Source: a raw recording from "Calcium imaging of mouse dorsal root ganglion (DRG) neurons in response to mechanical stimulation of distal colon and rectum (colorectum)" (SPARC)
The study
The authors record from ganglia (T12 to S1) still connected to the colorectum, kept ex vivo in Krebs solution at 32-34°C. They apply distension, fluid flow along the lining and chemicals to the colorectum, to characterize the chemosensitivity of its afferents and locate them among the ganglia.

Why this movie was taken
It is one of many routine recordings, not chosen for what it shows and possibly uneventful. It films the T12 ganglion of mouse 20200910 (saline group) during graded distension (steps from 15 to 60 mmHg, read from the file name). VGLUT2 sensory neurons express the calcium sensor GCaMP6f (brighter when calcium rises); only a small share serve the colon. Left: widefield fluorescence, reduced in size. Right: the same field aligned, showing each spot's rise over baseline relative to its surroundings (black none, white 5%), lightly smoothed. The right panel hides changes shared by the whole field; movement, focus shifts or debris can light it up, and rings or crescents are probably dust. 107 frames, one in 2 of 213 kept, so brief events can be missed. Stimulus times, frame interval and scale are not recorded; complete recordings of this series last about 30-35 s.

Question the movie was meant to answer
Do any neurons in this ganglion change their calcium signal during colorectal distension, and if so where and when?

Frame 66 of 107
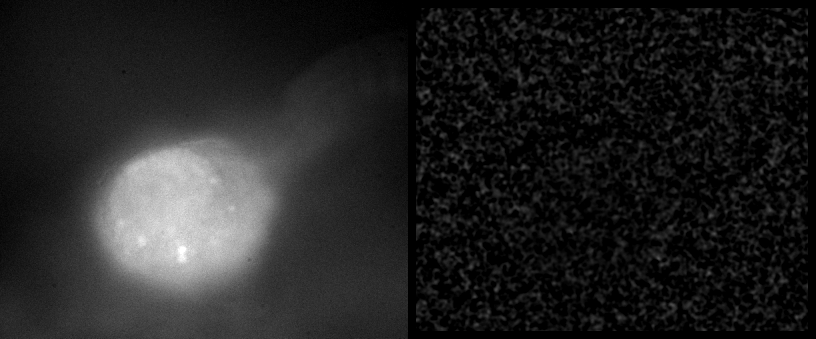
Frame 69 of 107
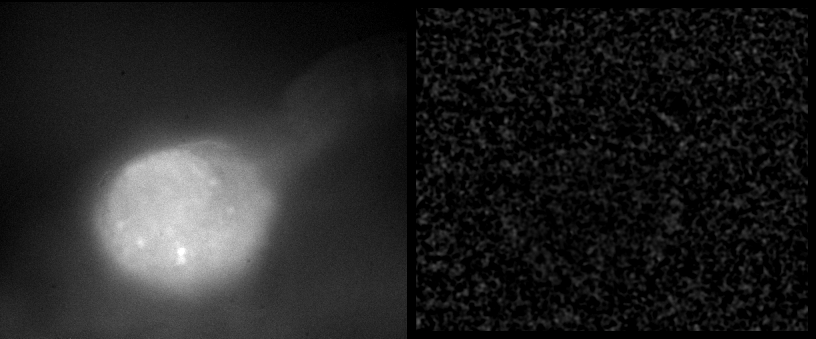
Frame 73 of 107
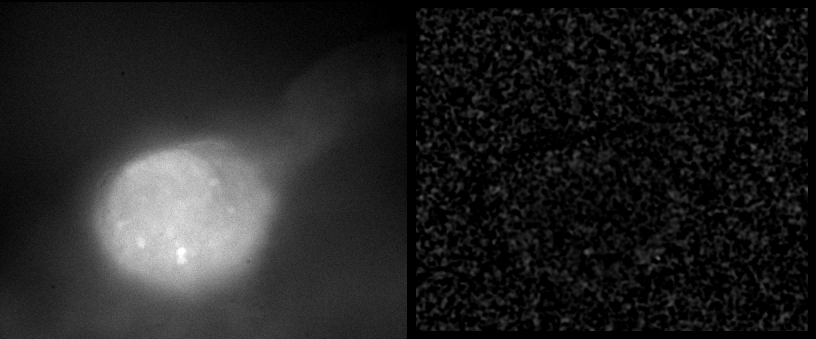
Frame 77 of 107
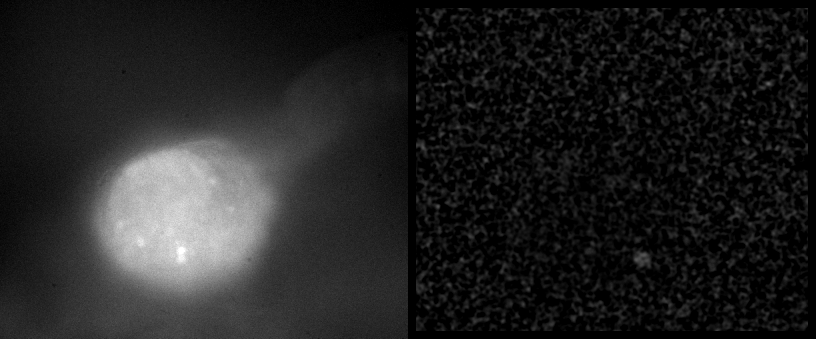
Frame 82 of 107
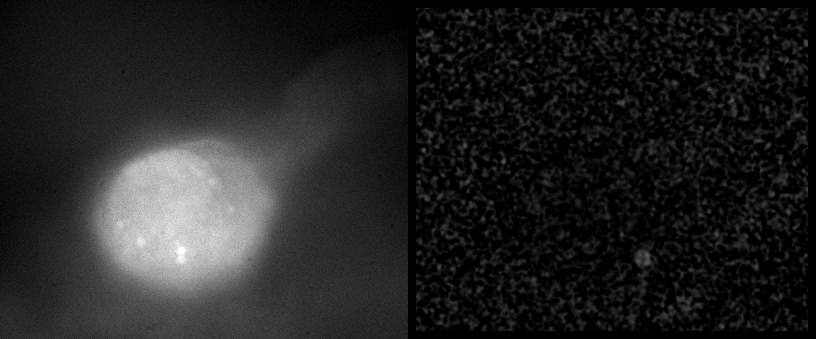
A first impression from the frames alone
One probable sensory neuron fires in a late, sustained bout. Frames: a faint, soma-sized patch appears at about frames 71-73. It is a compact spot of just over 2% at frames 75-77, a rounder disc of about 1.5% at 79-82, a trace at 85, and absent at 88. It is by far the strongest localized rise, and no bright cell marks it in the raw view. Established knowledge: GCaMP6f brightens quickly with somatic spiking and dims over about a second once spiking stops. Inference: a soma below focus fired repeatedly, because one burst should have dimmed clearly over the plateau. The disc holds and then disappears while the ganglion is still, which argues against dust or displacement.

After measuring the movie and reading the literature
One nerve cell brightens as distension ends
In a mouse sensory ganglion still connected to the gut, one cell-sized spot brightened once by about 2%, near the end of what tissue movement suggests was the strongest gut stretch; whether the stretch caused it is untested.

First, what is missing: valve times, full-resolution frames and a z-stack were not available, and the one repeat that could be tested failed. The event was seen once, in one spot.

That spot, the size of a nerve cell body, brightens near the lower right edge of this T12 ganglion. In the fluorescence panel it reaches 2.2-2.4% at frames 75-77, dips at 78, holds at 1.6-2.0% to 82 and is gone by 87. Over frames 75-83 it averages 1.9%, while none of 195 other sites exceeds 0.56%. Searching every position and time it is still the largest rise, though the margin is modest (1.31% against 1.01%).

Most artefacts fit poorly. Sites around the nearby speck are flat and the rise is there without registration. Fourteen sharper cells change by at most 0.56% in the same aperture. Three measurements speak against certainty. Single frames at this site jump at movement transitions (63 and 72). The speck itself gives a 0.84% artefact at frame 70. Some cells' contrast varies by up to 9%. The ganglion jerks by about a pixel at frames 69-75, so the onset is not clean and a focus change in one deeper cell is possible. Temporal smoothing is not the cause, since unsmoothed single frames show the event.

The tissue makes four growing excursions at about frames 7-18, 25-37, 45-57 and 62-74. These match the four 5 s pressure steps in the group's methods, but this is inference. On that reading the spot was quiet through three steps (within 0.35% of zero), rose around the end of the fourth and stayed bright afterwards.

A real calcium rise in one neuron is the likeliest account (about 80%). Repeated spiking is inferred from duration alone. Cause is open. A random onset would land within two frames of some step offset 21% of the time and of any transition 41%. The second recording of the same ganglion is flat at this site after the corresponding step (-0.05%), though at another focal plane. Another T12 ganglion shows five stronger rises at scattered times, so spontaneous firing is as likely as a gut response.

The nearest paper opened, PMC7991386, already reports T12 neurons responding to distension, so a responding cell is ordinary. I found nothing there on firing after release, and shallow searches gave no direct match. All that may be new is the timing, from one event.

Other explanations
1. Spontaneous bout (about 40%). For: 1 event only; 0 of 1 repeats; scattered long rises in T12 20201006; chance alignment 21-41%. Against: onset near the end of the strongest inferred step.
2. Local axial movement bringing a deeper bright cell into focus (about 15%). For: onset coincides with jerks; some single cells changed contrast by up to 9%; field brightness rises over frames 75-82 and falls after 87. Against: the brightness change is also in cell-free background; 14 other cells change by no more than 0.56% in the same aperture; gaps after steps 2 and 3 give only 0.17 and 0.21%. Not excluded for one deeper cell; needs a z-stack.
3. Dust or registration (about 4%). For: the speck 15 px away gives a 0.84% artefact at frame 70, and frames 63 and 72 jump at transitions. Against: plateau present without registration, ring flat.
4. Noise alone (below 1%): z 10.4.
5. Frames out of order: 70 and 74 resemble 65-68, while 69, 71-73 and 75 resemble each other; could blur onset, not the plateau.

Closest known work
Nearest: PMC7991386 (opened). Same: soma calcium rise during colorectal distension, T12 included. Differs: its distension classes are defined by responses to pressure levels; its criterion (3% within 200 ms) is not met here. Left as new: only the possible timing at or after release, from 1 event.
PMC6513768 (opened in part): same approach in L5-S1; no match for release or afterdischarge.
PMC6288476 (opened by keyword): review; muscular afferents also fire to contraction, an ordinary route to firing around step end.
PMC3791392 (opened by keyword): stretch-activated endings with contraction blocked; no off-response passage matched.
PMC13254814 (opened by keyword): bladder afferents to graded pressure; no off-response passage matched.
PMC12140901 (not opened): clustered spontaneous DRG firing after nerve injury; different condition.

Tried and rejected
Tests the claim needs. Run: unregistered trace, two registrations, motion regression, control sites, speck ring, focus in 14 cells, whole-movie search, chance alignment. Came out against stimulus causation: repeat in Lyr2 (0 of 1). Cannot be run: valve times, all 213 full-resolution frames, z-stack, repeated 60 mmHg in one plane.
Rejected: Lyr2 as a simultaneous second plane (step times and jerks differ); Lyr2 patch at 69-72 as a repeat (speck artefact). Discarded: first registration script (crashed); first event ranking in the two stacked movies (wrong split), redone in a check but uninformative. Off-response and afterdischarge searches gave no direct match; they cover titles and abstracts of open papers only, so are weak evidence.
Processing: the right panel is smoothed in time and space and relative to surroundings, so it could shape apparent onset. My traces use the left panel, size-reduced but not time-smoothed in my analysis, and show the event in single frames. Keeping 1 frame in 2 can hide brief spikes and alias the jerks and the dip at 78, but is unlikely to create a 10-frame local rise.

